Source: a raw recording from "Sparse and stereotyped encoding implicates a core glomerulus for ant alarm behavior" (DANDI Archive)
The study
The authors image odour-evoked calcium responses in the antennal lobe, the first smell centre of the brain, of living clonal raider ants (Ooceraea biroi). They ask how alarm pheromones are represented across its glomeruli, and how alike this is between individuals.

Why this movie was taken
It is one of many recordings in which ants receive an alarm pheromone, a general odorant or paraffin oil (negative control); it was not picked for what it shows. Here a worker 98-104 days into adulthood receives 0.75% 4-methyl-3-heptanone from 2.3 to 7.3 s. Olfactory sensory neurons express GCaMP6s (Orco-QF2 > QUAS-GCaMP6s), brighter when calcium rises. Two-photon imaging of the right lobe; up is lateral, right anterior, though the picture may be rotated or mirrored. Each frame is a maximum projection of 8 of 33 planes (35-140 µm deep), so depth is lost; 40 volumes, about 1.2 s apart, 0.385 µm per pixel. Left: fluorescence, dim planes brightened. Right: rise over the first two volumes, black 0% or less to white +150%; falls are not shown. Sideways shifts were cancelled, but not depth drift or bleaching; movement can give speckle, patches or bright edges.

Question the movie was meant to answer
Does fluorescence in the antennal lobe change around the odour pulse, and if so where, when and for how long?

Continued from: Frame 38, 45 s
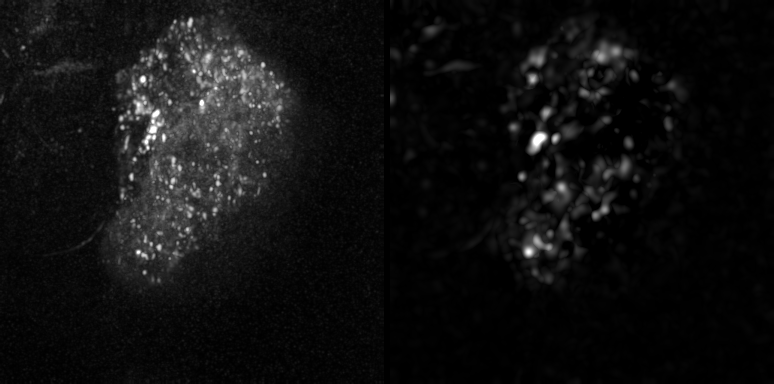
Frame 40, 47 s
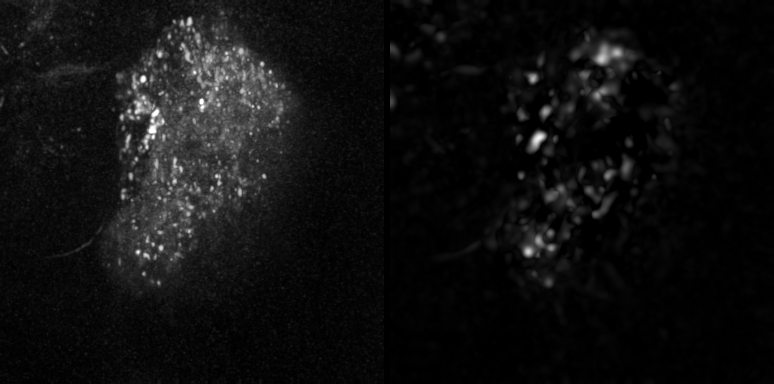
The lobe has probably moved or deformed again, so the brief strengthening and fading of signal is unlikely to be a coordinated burst from its sensory terminals. At 46 s the hook in the medial half fills out, but by 47 s it fades, the patch beside the posterior clump drops from saturation and the small spot next to it nearly vanishes. GCaMP6s decay could contribute. However, the strand outside the neuropil sharpens as the clump's bead column shortens, and an elongated rise near the anterior margin, lost at 46 s, reappears in a new shape.

A patch near the lateral end persists through all three volumes, so sustained local calcium cannot be excluded there, but nearly 40 s after valve closure it has no clear link to the pheromone.

As the recording ends, only one rise fits the pulse: the glomerulus-shaped patch lateral to the posterior clump, which filled by 5 s and faded unevenly by about 15 s. Repeated movement could have hidden other weak responses, and deeper or shallower planes are not shown, so silence elsewhere is not proven.

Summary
In insects generally, sensory neurons sharing a receptor converge on one glomerulus; odour opens Orco-containing channels, spikes reach the lobe and calcium enters the terminals. GCaMP6s here reports that input, not the lobe's output.

At 0 s the terminals rested, showing uneven, punctate fluorescence. During the pulse (2.3-7.3 s) one small, glomerulus-shaped patch just lateral to the posterior bright clump filled by 5 s, held a rise of roughly 20-25% to about 10 s, then faded unevenly to about 15% by 15 s. Curved rises at the medial-anterior margin also appeared by 5 s and broadened into rounder patches at 7-8 s. One of these lasted beyond 15 s, dipping at 11 s. The lobe was already drifting in depth, because structures outside the neuropil also changed.

At 17 s the lobe jolted: central puncta vanished, the fading ring-like patch was nearly lost and mottled rises filled the neuropil without matching overall brightening. Until 47 s, rises strengthened and faded repeatedly while the posterior beads regrouped and a strand outside the lobe came and went. Displaced or deformed tissue explains this better than coordinated input. A comet-shaped patch lasted from the jolt until about 41 s and flickered back later, but it was not tied to the pulse; a rise at the same place also appears late in other trials of this ant.

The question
Fluorescence does change around the pulse, and one change is probably sensory. The patch lateral to the posterior clump rises 1-2 s after valve opening and lasts about 10 s. Motion alone is an unlikely cause, because in a second trial of this ant with the same odour a patch of the same shape lights up in the same place from 5 s, more strongly (about 50%), and decays over many seconds, whereas a 4-methyl-3-hexanol trial leaves that place almost unchanged. In other recordings of this species alarm pheromones activate few glomeruli, a median of two in two-month-old ants given 48% 4-methyl-3-heptanone (PMC11265976), so a single weak response to 0.75% is plausible. In this trial it stands little above the motion, so my confidence comes mainly from the repeat.

The rounder medial-anterior patch is a weaker candidate. Its late onset is not itself against it, since clear rises in the 4-methyl-3-hexanol trial also begin near 7-8 s, but its course is interrupted and it only flickers in the repeat. The larger rises from 17 s onward accompany structural change: comparing 0 s with 18, 28, 34 and 47 s shows puncta rearranged and the strand altered. The ring-like patch also fades steadily in this ant's other trials, so its loss is no response. No widespread response is visible, but other weak ones could be hidden by movement, and other depths are not shown.

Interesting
1. Which glomerulus responds? In another ant, the same odour nearly doubled fluorescence in a patch near the lateral-posterior margin within 5-6 s of valve opening. It could be the same glomerulus, or a neighbour; I am moderately confident that a response occurs there and unsure of the match. Full-depth stacks of several ants, with paraffin oil and repeated doses, would test it.

2. The strongest movement began at 17 s, about 10 s after the valve closed. It could be part of an alarm-related motor response, or spontaneous muscle contraction or haemolymph pumping. My confidence that tissue moved is high; that odour triggered it, low, since the largest shifts in the second same-odour trial began nearer 23 s. Repeated pheromone and paraffin oil trials, with muscle recording and a calcium-insensitive marker, would test this.

3. A thin curved strand outside the neuropil reappears at the posterior-medial edge, in this and the repeat trial. It could be a trachea, a nerve branch or connective tissue. I am confident that it is not a glomerulus. Tracheal and neuronal labels would identify it.

4. Bright puncta and beads dominate resting fluorescence. They could be axonal varicosities, high-calcium terminals or, in a worker about 100 days old, autofluorescent granules; I cannot choose among these. Spectral imaging of age-matched ants lacking GCaMP6s would separate autofluorescence from sensor signal; a calcium-insensitive label would then separate expression from calcium.

